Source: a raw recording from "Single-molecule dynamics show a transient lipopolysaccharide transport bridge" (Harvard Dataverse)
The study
The authors use single-molecule TIRF microscopy of bacteria (inferred to be live Escherichia coli) with one dye-labelled subunit of the lipopolysaccharide (LPS) transport machine, LptA to LptE. These proteins carry LPS from the inner to the outer membrane. Some recordings track movement (0.1 s per frame); others measure spot lifetimes.

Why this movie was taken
It is one of a series varying arabinose (file labels 0, 1, 5, 15, 30; concentrations unknown) to induce LptC(G153R), a mutant with disrupted binding to LptA. This is dose 5. Grey is labelled LptC, the inner-membrane-anchored subunit; tag and dye are unknown, and the record does not make clear whether the label is on a separate LptC copy or on the mutant. Single panel, no cell outlines; no stimulus recorded during filming. 150 frames, 0.10 s apart, 0 to 15.2 s, from the start of a 51 s recording. Spot-rich 30.7 µm crop, 0.080 µm per pixel after 2x enlargement, smoothed, static background subtracted, fixed contrast, bright objects saturated, no bleach or drift correction. Only the cell side next to the coverslip is lit. Spots can vanish by bleaching, blinking or leaving the lit zone; some may be dye on the glass.

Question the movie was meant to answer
How do labelled LptC molecules move when LptC(G153R) is induced at this dose?

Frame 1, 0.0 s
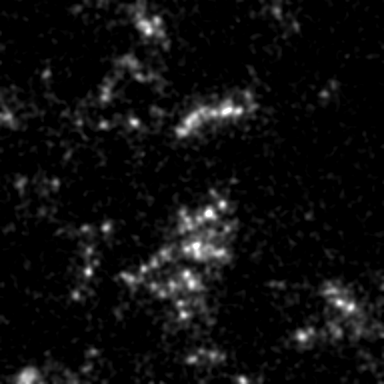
LptC sits at the start of the bridge that carries LPS across the *E. coli* envelope. In other work, the LptB2FG ATPase pulls LPS out of the inner membrane and passes it through LptC's periplasmic domain to LptA, which spans the periplasm to LptD/LptE in the outer membrane. LptC is held in the inner membrane by a single helix. An unbridged LptC should therefore diffuse there, alone or with LptB2FG, whereas one joined through LptA to the poorly mobile outer-membrane translocon should be nearly tethered. LptC(G153R) binds LptA poorly, so movement tests how far bridging restrains LptC. If the label is on the mutant, it should read out lost tethering directly; if on another copy, it would report competition for LptB2FG sites.

Induction preceded filming, so the cells are presumably already carrying the mutant. LptC appears as separate spots and as crowded patches where neighbouring molecules merge, probably on several adjacent cells. One curved band about 6 to 7 µm long probably follows one long cell or two end to end. Its continuous signal suggests dense LptC along the envelope, not necessarily a cluster. Isolated spots could be sparse LptC or dye on glass. A single frame cannot separate tethered from diffusing molecules.

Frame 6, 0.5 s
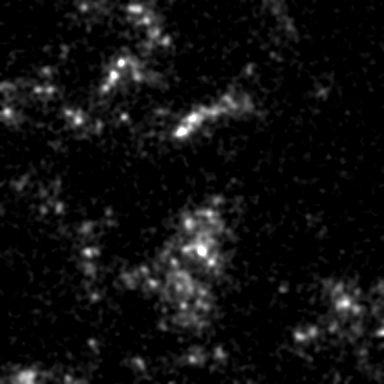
LptC molecules are not all equally restrained: some hold position while their neighbours rearrange within half a second. In the largest crowded patch, one LptC spot stays within roughly 0.2 µm from 0.1 to 0.5 s. Another near the patch edge barely shifts until 0.4 s, then is gone, by bleaching, blinking or departure. Around them, the chain of spots running out from the patch breaks up over the first 0.3 s.

In the long curved cell or pair, LptC signal is strongest toward one end at first and toward the other by 0.3 to 0.5 s, while the outline stays put, so the cell itself is not moving. Because those ends lie several micrometres apart, too far for typical membrane diffusion in this time, this is probably local shuffling plus dye loss, not one molecule crossing.

The steady spots probably include bridged LptC, though overlapping molecules or glass-bound dye could also look fixed. The rearranging ones fit unbridged LptC diffusing in the inner membrane.

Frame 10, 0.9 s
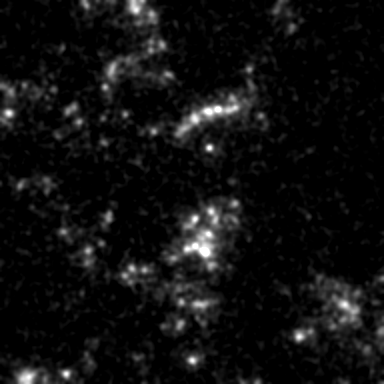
LptC keeps behaving as a mixture of held and rearranging molecules. In the largest patch, the brightest LptC spot persists in every frame and creeps only about 0.3 µm in 0.4 s, while fainter neighbours regroup from frame to frame. That fits restraint, perhaps by bridging, but does not prove it: slow diffusion or several overlapping molecules could give the same path. Other holds are brief. In the cell above and to one side, a short row of LptC stays together until 0.7 s, then disperses or goes dark by 0.8 to 0.9 s, as release or dye loss would produce.

In the curved cell, LptC signal is strong at one end until 0.6 s, dims at 0.7 s, then brightens mid-cell by 0.9 s. Dye loss alone, favoured earlier, cannot explain this recovery; LptC probably enters from unlit membrane, regroups locally or stops blinking.

An isolated spot about 3 µm from that cell, absent at 0.8 s, is more likely dye on glass than LptC that left its membrane.

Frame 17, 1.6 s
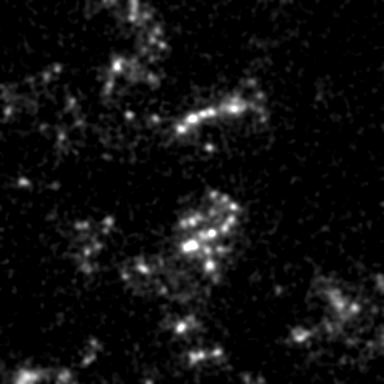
Most LptC restraint here is temporary: molecules hold position for a few tenths of a second, then vanish or give way to others. In the largest patch, the brightest LptC spot stays within about 0.1 µm until 1.2 s, weakens by 1.4 s and is gone by 1.5 s. Another appears about 1 µm away at 1.5 s, too far for a single-helix membrane protein to travel likely in 0.1 s, so it is probably a different molecule. A neighbouring spot lasts the whole interval within about 0.5 µm, while a third is bright only from 1.1 to 1.3 s. Below the patch, an LptC spot switches on abruptly at 1.3 s and then barely moves.

These stops could be brief capture by LptA bridges, but bleaching, blinking or chance overlap could also set their length. In the curved cell, LptC regroups from mid-cell toward both ends within an unchanged outline. The isolated spot near it keeps exactly its position, strengthening the case for dye on glass.

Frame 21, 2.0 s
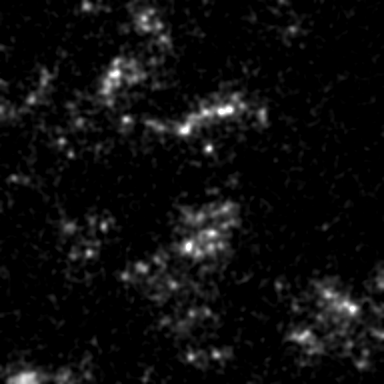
LptC still splits into held and mobile molecules, but even the long-lived holds begin to wear away. In the largest patch, the dominant LptC signal stays within about 0.2 µm, yet narrows from an elongated shape to a compact spot by 1.9 to 2.0 s. That suggests two or more molecules lay together and one left or went dark, so its brightness should not be read as one strongly tethered LptC. The separate LptC spots along the patch's far rim give way to diffuse signal by 1.8 s, as expected if unbridged molecules move during each exposure, though dye loss would also thin them.

Just below the patch, one LptC spot fades by 1.9 s; another farther away holds until 1.8 s, weakens and is gone at 2.0 s. Meanwhile, at one end of the curved cell, LptC brightens and stays nearly fixed from 1.7 s. Holds therefore start and end independently, consistent with reversible bridging, but blinking or bleaching could also set their lengths.

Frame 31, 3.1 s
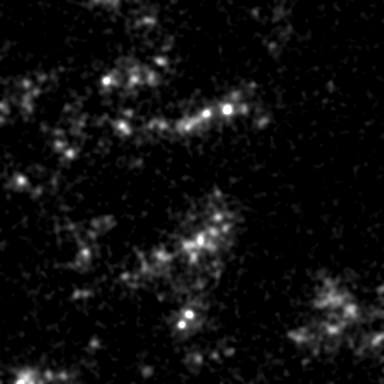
LptC now shows a hold longer than most of those before it, while other molecules drift or lose their holds. In the curved cell, LptC about 2 µm from one end begins as a close pair, fuses by 2.3 s and then stays within about 0.15 µm to 3.1 s. That steadiness fits a bridged LptC, though immobile dye cannot be excluded. Near the cell's other end, LptC gathered since 1.7 s brightens, splits into two by 2.8 s and is diffuse by 3.1 s, as release or dye loss would produce.

In the largest patch, the dominant LptC signal creeps about 1 µm over the interval in steps of 0.3 µm or less. That argues against a firm tether and suggests slow diffusion, or successive molecules. Below it, LptC returns by 2.4 s to the very place where a spot was lost at 2.0 s and stays put, and a second spot about 1 µm away is bright by 2.9 s. Return to one place fits a lasting capture site or a blinking fixed dye.

The isolated spot vanishes, briefly returns at the same place, then goes dark. Such blinking means that hold lengths cannot be read directly as bridge lifetimes.

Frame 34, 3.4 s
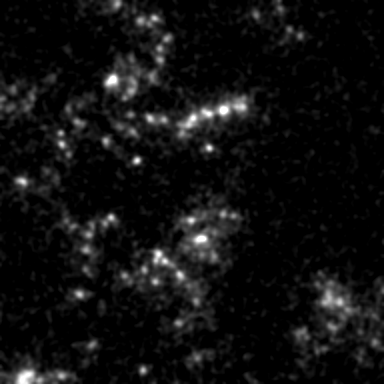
LptC holds are ending and persisting side by side. Just below the largest patch, the two neighbouring LptC spots are lost one after the other: the one nearer the patch dims from 3.2 s, while the farther one weakens at 3.3 s and is gone by 3.4 s. Loss within about 0.2 s of each other fits independent release into fast diffusion, but also bleaching or blinking, because no departing track can be followed.

In the largest patch, the dominant LptC signal now stays within about 0.2 µm while its neighbours regroup into new rows. It turns from elongated one way to elongated the other, so it is probably two or more slow molecules close together. In the curved cell, the long-lived LptC hold near one end survives, though it shifts about 0.3 µm, so its restraint is not perfectly rigid. LptC near mid-cell is bright at 3.2 s, then spreads into a dimmer row.

Two other spots brighten by 3.3 s and barely move. One is the isolated spot about 3 µm from that cell, back at exactly its old place, as blinking dye on glass would be. The other, about 4 µm beyond the cell's end, lies beside a sparsely labelled group of cells, so it could be LptC held in one of them.

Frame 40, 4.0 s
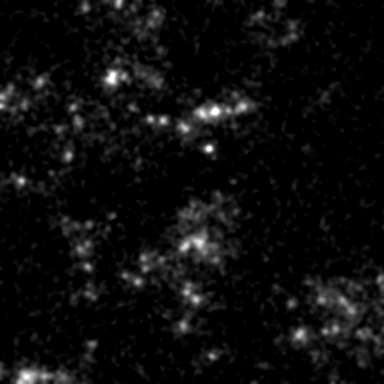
LptC holds again end at different times in neighbouring cells, so restraint appears to be set molecule by molecule. Beside the largest patch, a pair of LptC spots merges at 3.5 s into one bright spot that stays within about 0.2 µm, dims at 3.8 s and leaves only diffuse signal by 3.9 s. In the patch, the dominant LptC signal holds until 3.8 s, then blurs; by 4.0 s two spots lie about 1 µm apart, which fits loss of a slow group followed by regrouping, or dye loss and replacement.

In the cell above and to one side, one LptC spot stays within about 0.2 to 0.3 µm throughout while the surrounding ring and chain disperse. This is the clearest candidate for bridging here, although overlapping copies could also look this steady.

LptC in the curved cell keeps regrouping. The spot beside the sparsely labelled cells goes dark by 3.6 s, after about 0.3 s in one place, as a brief hold or dye loss would. The isolated spot dims and recovers in exactly the same place, strengthening the case for blinking dye on glass.

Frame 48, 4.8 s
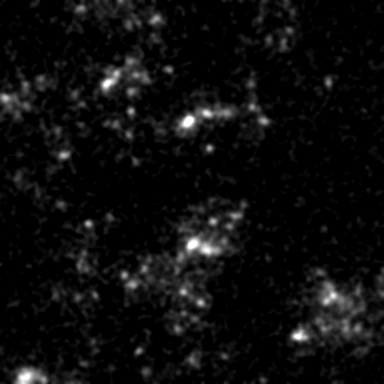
LptC holds both break and form on this timescale, and a new hold builds at one end of the curved cell. There LptC brightens from 4.0 to 4.3 s, stretches by 4.5 s, separates into weaker spots at 4.7 s, then becomes compact again about 0.5 µm from its start. That suggests a few slow or loosely restrained molecules, not one rigid bridge. Near mid-cell, another LptC signal stays within about 0.3 µm until 4.4 s and then fades.

The spot I called the clearest bridging candidate, in the cell above, now looks weaker: it divides at 4.3 s, is diffuse at 4.4 to 4.5 s and reappears nearby by 4.7 s. It was probably several molecules; release and recapture, replacement or blinking could explain the return.

A better candidate sits at the edge of the cell group beyond the largest patch, where LptC stays within about 0.2 µm throughout. The hold is not new: LptC has been seen there since the first frame, faded at about 3.0 to 3.6 s and turned bright and compact from 4.2 s. Dye on glass could do the same.

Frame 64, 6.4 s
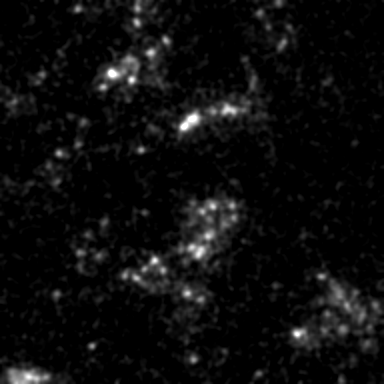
LptC restraint now spans very different lifetimes. The candidate at the edge of the cell group beyond the largest patch stays within about 0.2 µm for the full 1.6 s, extending its bright hold past 2 s while LptC in the cells beside it keeps regrouping. It changes from elongated to compact by 6.1 s, as if a more mobile companion left or went dark. It is not rigid, however: it creeps about 0.2 µm over the interval, whereas the isolated spot near the curved cell scatters by only about 0.02 µm until it goes dark for good at 6.0 s. Restrained but slowly moving LptC therefore fits the candidate better than dye on glass does.

In the largest patch, the dominant LptC signal breaks into a row by 5.1 s, then a spot re-forms within about 0.5 µm by 5.6 s. Recapture, replacement or blinking could each explain this.

The hold at one end of the curved cell persists but alternates between one compact spot and a close pair about 1 µm apart, supporting a small group of loosely restrained LptC rather than one rigid bridge.

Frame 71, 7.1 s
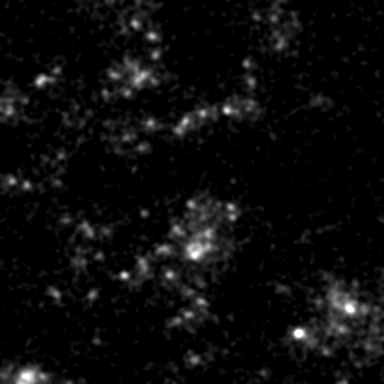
LptC gathers and then loosens again within under a second, so its holds here look like brief local encounters as much as firm tethering. In the largest patch, a group of LptC spread over about 1 µm condenses into a bright pair by 6.7 s and a compact spot at 6.9 to 7.0 s, then spreads into dimmer signal by 7.1 s. Slow molecules converging and separating would do this, but overlap or dye blinking could too.

The LptC hold at one end of the curved cell splits from 6.5 s and thins to a weak row by 6.9 s. In the cell above, another hold fades after 6.6 s. By contrast, LptC at the edge of the cell group beyond the patch stays within about 0.2 µm, while a second spot brightens in a neighbouring cell of that group by 7.0 s.

The isolated spot near the curved cell stays dark, so its loss at 6.0 s was probably bleaching. Another spot, alone between the patch and the neighbouring cells since about 6.2 s, holds one position at low, steady brightness, as a single dye on glass would.

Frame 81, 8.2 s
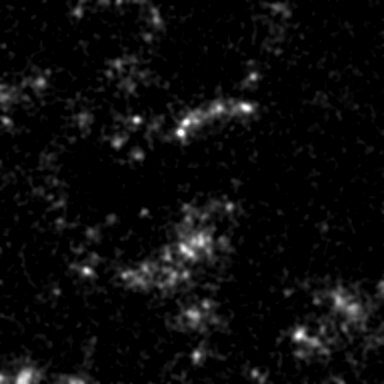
LptC redistributes within cells while most of its holds stay brief. In the largest patch, the bright group loosens by 7.3 to 7.4 s into spots around the patch. LptC then concentrates again on the same side from 7.7 to 8.0 s, and by 8.2 s it splits into several spots. Because this recurs within about 1 µm, local molecules probably meet and part repeatedly, though replacement or blinking could look alike.

Beside the patch, one bright LptC spot at 7.3 s gives way to a row of spots by 7.9 s and a continuous band about 5 µm long by 8.2 s. The places LptC visits there trace several short rods lying in different directions, so the band is LptC in two or more neighbouring cells at once, not one molecule or one cell being explored end to end.

At one end of the curved cell, LptC holds near one place from 7.7 s, then is brightest about 0.8 µm nearer the tip by 8.2 s. The long-lived edge candidate stays within about 0.2 µm past 4 s but dims by 8.2 s, while the second hold, in a cell beside it, spreads.

The isolated spot near the curved cell remains dark, whereas the newer lone spot keeps its place.

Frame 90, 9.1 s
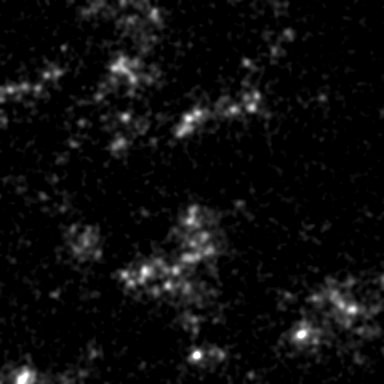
LptC keeps switching between holding and spreading, and the curved cell shows the switch best. At the end nearer the largest patch, LptC is compact and bright at 8.4 to 8.5 s, elongates from 8.6 to 8.8 s into a streak about 2 µm long along the cell by 9.0 s, then breaks into dimmer spots at 9.1 s. One membrane protein is unlikely to cover that distance in time, so several LptC molecules probably spread from the hold and join neighbours.

In the largest patch, the bright group disperses by 8.5 s and re-forms as separate spots by 9.0 s. In the cells beside it, one LptC spot stays within about 0.2 µm from 8.6 s.

The edge candidate's dimming was temporary: it is bright again by 8.4 s. It has also moved, by about 0.3 µm between 8.0 and 9.1 s, while the lone spot between the cells has not, so neither the stage nor a glass-bound dye explains the shift. A slow LptC group, or exchange of molecules at a shared site, fits better than one rigid bridge.

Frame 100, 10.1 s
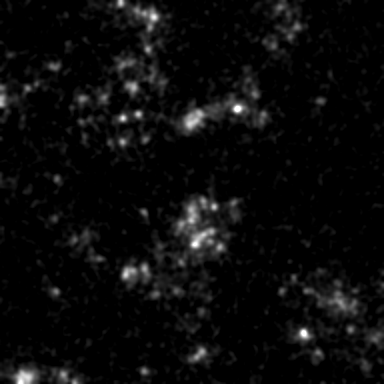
LptC continues to concentrate and spread within each cell, with holds ending independently. Beside the largest patch, one LptC spot stays within about 0.1 µm and is brightest at 9.2 to 9.5 s, then weakens by 9.6 s and leaves only diffuse signal by 9.8 s. By 10.1 s, a bright spot sits about 1 µm away beside a weaker one at the old site. Release and capture at a second site in the same cell would do this, but so would bleaching and arrival of another molecule.

Below the patch, another LptC holds within about 0.2 µm until 9.9 s, then fades and elongates by 10.1 s, as if a small group loosened. In the curved cell, LptC spreads almost evenly by 9.6 s, then regroups: a spot about 1.5 µm from the far end brightens from 9.9 s and shifts about 0.4 µm toward that end by 10.1 s, so this membrane is probably being resampled rather than emptied.

The edge candidate is still bright, about 6 s after it became compact, but it has crept about 0.4 µm since 8.0 s. So long a stay is unlike every other here, yet dye on glass would not move, which favours a slow or exchanging group of LptC.

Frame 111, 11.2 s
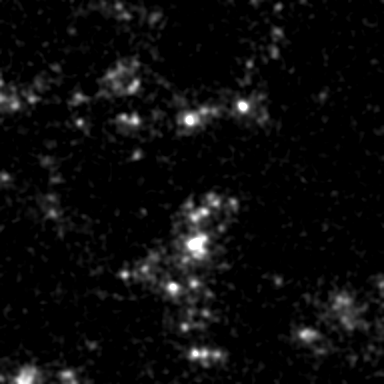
LptC's longest hold now loosens. The edge candidate stays compact until 10.6 s, more than 6 s after I first picked it out, then dims, becomes an elongated streak about 1.5 µm long at 10.9 s and starts to tighten again by 11.2 s. A slow group loosening, or a held LptC letting go while others pass, would do this; a single fixed dye would not.

In the largest patch, LptC disperses by 10.5 to 10.6 s, then gathers again on the same side into a compact, very bright group by 11.2 s, another local regrouping that replacement or unblinking could mimic. Beside it, one LptC holds within about 0.3 µm from 10.5 to 10.9 s and is gone by 11.0 to 11.1 s. A bright spot nearly 3 µm away switches on at 10.9 s while the first is still lit, so it must be a different molecule, and it then keeps its place to 11.2 s. In the curved cell, LptC re-forms compact holds near both ends, so capture looks local.

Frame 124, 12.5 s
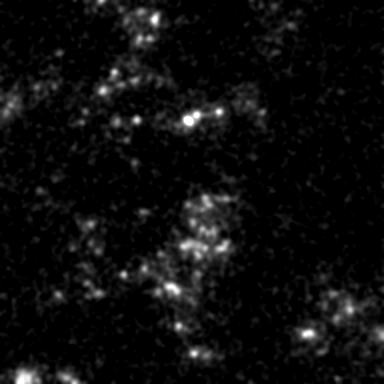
LptC now shows that loosening can be undone. The edge candidate, still slightly elongated at 11.2 s, recovers a bright core by 11.4 s and keeps it to 12.5 s, about 0.3 µm from where it was compact at 10.6 s. So I overread that streak as its hold ending. More likely, several LptC molecules share a restrained site and loosen and tighten together, or exchange there.

The curved cell's two holds part ways. The one at the far end is gone by 11.4 s, whereas the one nearer the patch stays within about 0.2 µm for most of the interval while LptC elsewhere in the cell forms a row by 11.8 s, nearly disappears at 12.1 s and regroups. By 12.5 s a second spot lies about 0.8 µm from that hold, probably another LptC arriving or parting.

In the largest patch, the bright group persists to 11.8 s, weakens by 12.1 s and spreads into a broken row by 12.5 s. In the cells beside it, a spot lost by 11.6 s returns at nearly the same place by 12.4 s, which fits recapture at a lasting site or dye blinking.

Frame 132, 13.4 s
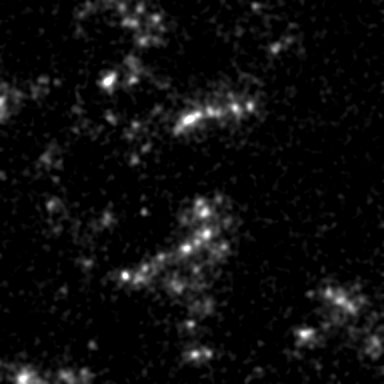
LptC exchanges between concentrated and spread states again, and the curved cell's hold now looks like part of a wider pool. The hold nearer the patch loses its compact core by 12.9 s, and LptC forms a nearly continuous row about 5 µm long by 13.0 s. The old site brightens again from 13.1 s while the row persists. Several unbridged LptC molecules sharing one membrane and pausing locally would do this, though blinking could add to it.

In the largest patch, the broken row disperses into scattered LptC by 12.9 to 13.0 s. In the band beside it, the spot I suggested might mark a lasting capture site is gone by 12.9 s, so it gains no support. At the band's tip, another LptC stays within about 0.2 µm throughout while its brightness fluctuates, as bridging or fixed dye could give.

In the cell above, two LptC spots fade by 13.1 s and one bright spot appears between them by 13.3 s, by convergence, arrival or unblinking. The edge candidate dims at 12.9 s and recovers in place.

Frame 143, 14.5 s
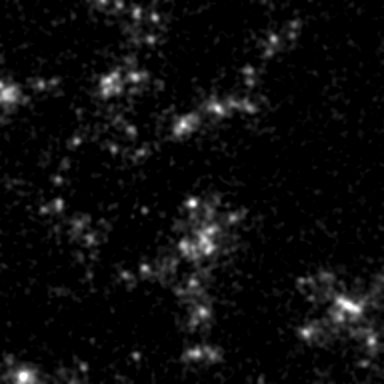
LptC keeps cycling between pooled and spread states, and another steady hold ends. At the tip of the band beside the largest patch, LptC stays within about 0.2 µm until 13.9 s, weakens sharply by 14.1 s and leaves only faint signal there. The spot brightening about 1.5 µm away by 14.3 s cannot be linked to it. Fixed dye that bleached, or a bridged LptC letting go, both fit.

In the curved cell, LptC dims to an almost even row at 13.9 s, condenses into two compact spots by 14.3 s and loosens again by 14.5 s. Such a quick return favours mobile LptC pausing within a shared pool over permanent loss by bleaching, though blinking could contribute.

In the largest patch, scattered LptC gathers into a tight group at 14.3 s and begins to spread at 14.5 s, when a separate spot appears at the far rim. The edge candidate persists with fluctuating brightness, while LptC in a neighbouring cell of its group concentrates into a streak about 2 µm long.

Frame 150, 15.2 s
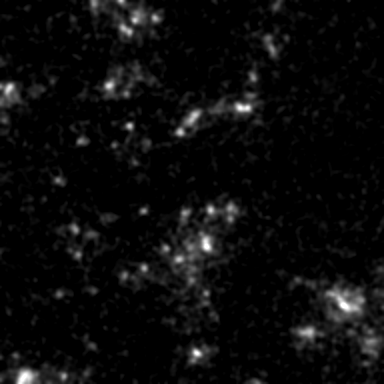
LptC ends this stretch as it began, mostly pausing and re-spreading within each cell while a few positions stay occupied. In the curved cell, LptC tightens at the end nearer the patch by 14.7 s and stretches along the cell from 14.9 s. The brightest signal then shifts through mid-cell to a close pair at the far end by 15.2 s. Covering about 4 to 5 µm in 0.5 s is too fast for one membrane protein, so different molecules probably pause, lose focus or blink in turn.

In the largest patch, the group dims and spreads by 15.1 s and leaves one compact spot at 15.2 s, while a row of LptC forms along the far rim. In a separate cell below the patch, LptC brightens abruptly at 14.9 s and holds within about 0.2 µm. The tip of the band, by contrast, stays at the faint level it fell to at 14.1 s, so its brighter hold has not returned. The edge candidate persists, alternately compact and elongated. LptC has been seen there since the first frame, but its centre has crept by more than 0.5 µm, which fits a slow or exchanging group rather than fixed dye or one rigid bridge. Without linked tracks or another dose, the mutant's effect remains unresolved.

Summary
LptC carries LPS from the LptB2FG extractor in the inner membrane to the LptA bridge. In other work, bridging links LptC to the poorly mobile outer-membrane translocon, so a bridged LptC should be nearly still. An unbridged one should diffuse: a model single-helix protein in this membrane has a diffusion coefficient near 0.4 µm²/s (PMC4276291), or roughly 0.4 µm per frame. This movie shows both held and redistributing LptC. Many holds lasted tenths of a second to about a second (0.1 to 2.0 s). A few were longer: in the curved cell one stayed nearly still from 2.3 to 3.1 s and another for most of 11.1 to 12.5 s.

LptC repeatedly gathered and spread inside unchanged cell outlines, as in the largest patch at 6.9 to 7.1 s and 10.5 to 11.2 s. In the curved cell it formed a row at 13.0 s, two compact spots at 14.3 s and a pair at the far end by 15.2 s. Total signal in that cell fell by only about a fifth, so bleaching alone does not explain the fading. The edge candidate was occupied throughout the film, but its centre crept about 0.7 µm, mostly between 8 and 11 s, so it is not one fixed dye or rigid bridge. An isolated spot off the cells behaved as fixed dye should: it scattered by about 0.02 µm, blinked and went dark at 6.0 s.

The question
Partly answered. At this dose, labelled LptC moves heterogeneously: some molecules pause within 0.1 to 0.3 µm while others rearrange between exposures. Mobile, unbridged LptC with brief captures fits this, but the mixture is not special to the induced cells, because two uninduced fields also hold both kinds.

The balance may differ. Among short tracks of well-separated spots, without sites that stayed bright throughout, about 13% moved less than 0.15 µm in 0.4 s here. The figure was about 14% in two other fields at this label, 24 to 25% in the two uninduced fields and 12% in one field at label 15. That is the direction expected if LptC(G153R) loosens the tether. It is tentative: fields are few, the induced ones carry more spots, and the difference shrinks with a looser limit. The movie cannot give bridge lifetimes or a true tethered fraction, because crowded spots overlap and vanish by bleaching, blinking or leaving the lit zone. Which LptC copy is labelled also remains unknown.

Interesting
First, LptC returns to the same places. The largest patch keeps re-forming a bright group within about 1 µm, and a site below it was occupied at 1.3 to 1.9 s and again at 2.4 to 3.3 s. Clustered translocons, one or two more heavily labelled cells, or membrane closest to the glass could explain this. Confidence in the recurrence is moderate, in its cause low. Co-imaging LptD and a uniform membrane dye would separate these.

Second, the edge candidate stays occupied yet creeps, which suggests a slow or exchanging group of LptC. Confidence is moderate. Sparser labelling, fixed cells and photobleaching-step counts would test it.

Third, LptC's own movement maps the cells. Over the film, the places it visits resolve the wide patches, and the ring-like group above, into rods packed side by side, mostly about 0.7 to 1 µm apart. Phase images of other fields in the set show the same packing. Patch width is therefore no sign of rounded cells, and a band crossing a patch can be LptC in several cells at once. Confidence is high for the packing; a membrane dye in this field would confirm each outline.

